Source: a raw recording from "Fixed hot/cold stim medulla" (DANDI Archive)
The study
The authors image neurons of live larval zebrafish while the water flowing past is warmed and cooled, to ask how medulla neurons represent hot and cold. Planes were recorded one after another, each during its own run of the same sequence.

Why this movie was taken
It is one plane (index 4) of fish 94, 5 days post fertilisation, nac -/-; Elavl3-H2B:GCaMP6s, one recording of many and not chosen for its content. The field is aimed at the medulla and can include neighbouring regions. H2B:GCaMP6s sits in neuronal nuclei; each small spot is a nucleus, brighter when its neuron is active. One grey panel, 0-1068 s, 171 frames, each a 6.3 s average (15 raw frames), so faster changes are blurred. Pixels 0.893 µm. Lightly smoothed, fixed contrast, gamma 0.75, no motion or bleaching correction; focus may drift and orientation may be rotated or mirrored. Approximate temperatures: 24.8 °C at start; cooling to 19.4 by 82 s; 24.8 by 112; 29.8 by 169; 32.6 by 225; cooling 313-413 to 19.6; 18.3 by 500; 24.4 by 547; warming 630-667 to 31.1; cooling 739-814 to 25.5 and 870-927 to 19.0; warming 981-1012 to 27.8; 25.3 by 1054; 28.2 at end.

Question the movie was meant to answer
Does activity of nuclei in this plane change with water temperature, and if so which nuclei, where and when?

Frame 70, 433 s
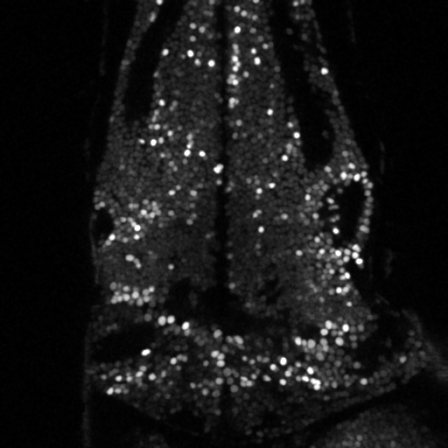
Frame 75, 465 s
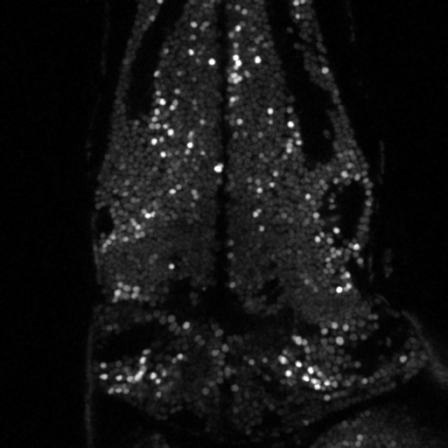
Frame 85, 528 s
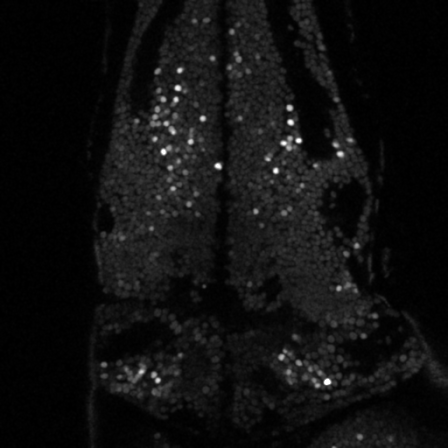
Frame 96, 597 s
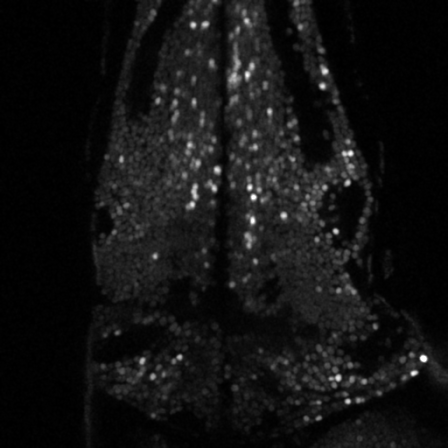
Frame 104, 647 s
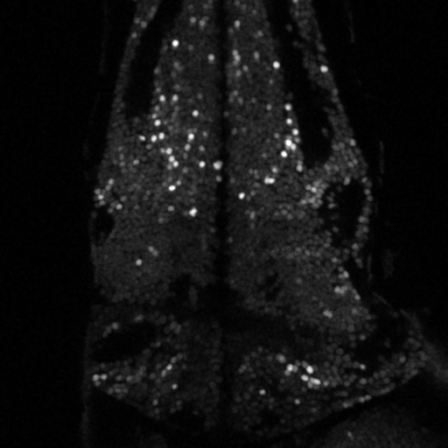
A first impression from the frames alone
Midline cell is suppressed as warming ends, including when the water only returns to baseline. The cell is bright in cold frames and dim in most hot ones, but it is also conspicuously dim at 547 s, just as rewarming from cold reaches baseline, and bright again by 578 s at almost the same temperature. A similar dip is seen at 119 s, after the first rewarming, and it dims again at 647 s and 1005 s during warming. The earlier note read the 541-547 s dip as unrelated to temperature. Its repeated timing instead suggests inhibition or undershoot driven by rising temperature in an otherwise tonic cell. Inhibition is inferred; the 119 s frame is slightly smeared.

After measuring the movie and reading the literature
Cold-preferring midline neuron dims once as rewarming ends
In one recording of one fish larva, a cold-preferring nucleus on the brainstem midline truly went dark for about 15 seconds as one rewarming ended, but only 5 of its 21 dips fell near an end of warming, so a rule that rising temperature suppresses it is not established.

The tests that the rule needs did not support it. Given temperature, warming rate adds almost nothing to the cell's brightness (R2 +0.005, circular p 0.48), and the seven warming ends together do not differ from shifted times (p 0.07 and 0.17). Only 5 of 21 prominent dips lie within 13 s of a warming end. The subset of rewarmings from cold gives p 0.02-0.03, but I chose it after seeing the dips. Behaviour and transmitter cannot be tested here.

What is seen is one real event. A bright nucleus just left of the midline, touching a second nucleus, fades from 8.1 at 528 s to 2.2 at 547 s as the water reaches 24 °C, and is at 6.9 in the next frame. Neighbouring nuclei keep their texture (correlations 0.92-0.93), so loss of focus is very unlikely. A gradual fall over 10-12 s is what a pause in firing might look like through a slow nuclear indicator, which is inference.

The reader's other frames are weaker. At 113-119 s the dip is modest and followed by swings between 5.1 and 8.4 at constant temperature in similar focus. At 647 s a slow decline begins and continues in steady heat. At 1005 s the dip is slight and the focus changed. There is none at 225 s.

The nucleus prefers cold: median 8.8 at 18-20.5 °C, 7.3 near 25 °C, 5.4 above 29 °C. I favour loss of cold drive plus an irregular baseline. Against me: that alone does not predict 2.2 at a temperature that usually gives about 7.3, and cold-type nuclei as a group do not rebound within 20-30 s (ratio 0.97-1.07). Also, 28 of 412 nuclei in the plane dip and rebound in that window, so the event is not wholly private to this cell.

Could the data processing produce it? Averaging 15 raw frames blurs the time course and can turn an abrupt change into a step over one or two frames; it cannot make a fourfold loss in a sharp field. Clipping at 9.39 hides changes in cold and compresses dips there. A single plane without motion correction makes smeared dips (163 s) and shifted ones (1005 s) unreliable.

No nucleus in the five other movies was identified as this cell. No source paper was found. Cool-driven ongoing firing suppressed by warming is known in mouse skin afferents (PMC7272120). What remains is one cell in one fish.

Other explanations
1. Warming-driven inhibition or undershoot (the reader's), about 20%. For: low residuals at the 112 and 547 s ends (circular p 0.03) and at the three rewarmings from cold (p 0.02-0.03), but those sets were chosen after seeing the dips. Against: all 7 ends p 0.07 (minimum) and 0.17 (mean); warming rate adds 0.005 to R2 (p 0.48); no deep dip at 1012 s. Dim frames (<0.75 of local median): 6 of 37 warming, 2 of 46 cooling, 11 of 88 steady. Rate was interpolated from approximate times.
2. Spontaneous or state-linked pause that happened to fall at 547 s, about 20%. For: 16 of 21 dips are elsewhere. Against: the deepest is at a rewarming end. No tail record; residuals do not follow image sharpness, a crude motion proxy (r 0.01).
3. Focus or motion artefact at 547 s, below 5%; probably contributes at 163 and 1005 s and may at 729 s.
4. Global dimming: the median nucleus was 1.14-fold brighter before, against about 4-fold here; but 28 of 412 nuclei dip and rebound over 1.5-fold in the same window and 3 do the reverse, so the cell is the largest dip (2.65-fold) of a minority.

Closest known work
Nearest, PMC7272120 (passages read): mouse skin C-fibres with cool-driven ongoing activity suppressed by warming, TRPM8 dependent. Same: tonic cool-driven activity falling on warming. Differs: peripheral, mammal, many fibres. What is left as new is only one midline fish medulla nucleus of this sign with one deep pause.
PMC4843090 (passages read): insect cold receptors excited by cooling, inhibited by warming; differs in animal and level.
PMC4751628 (passages read): larval zebrafish raphe tph2 neurons tonic in dark and inhibited by light; different stimulus, and nothing here shows the cell is serotonergic.
PMC5059653 (abstract only): model of mammalian cold-receptor transients; a lead.

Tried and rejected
Tests the claim needs and their outcome: (a) trace against temperature and its rate, came out against a rate effect; (b) alignment to all 7 warming ends, not significant; (c) focus at each dip, passed at 547 s, adequate at 113-138 s, failed at 1005 s; (d) same cell in other planes or fish, not found; (e) transmitter, behaviour and repeated identical rewarmings, cannot be run.
Two-dip signature over all nuclei: plane 1 30 of 387 (shifted times 0-9), plane 3 8 of 459 (0-5), plane 4 10 of 517 (0-12), plane 5 10 of 525 (0-11), fish 72 2 of 397 (0-11), fish 71 1 of 269 (0-1). Planes 1 and 3 exceed their shifted range; this is not focus-controlled, and of the hits 18 of 30 and 2 of 8 prefer cold. Counts of dipping nuclei near 547 s were ordinary in planes 3, 4 and 5 (rank 0.47-0.61) and high in plane 1 (0.94); near 107 s they were high in all four (0.87-0.97).
Population undershoot: cold-type medians rise from 538-558 to 598-622 s in 6 of 6 movies, but so do non-selective nuclei in 6 of 6, and focus drifts (texture correlation 0.48-0.89), so not claimed.
Plane-5 midline nuclei (178,219) and (186,229) are bright after rewarming, the opposite; (153,236) is a plain cold cell dim until about 621 s. Two-Gaussian separation of the touching nuclei was unstable when one was dim. Two scripts failed and were rerun.

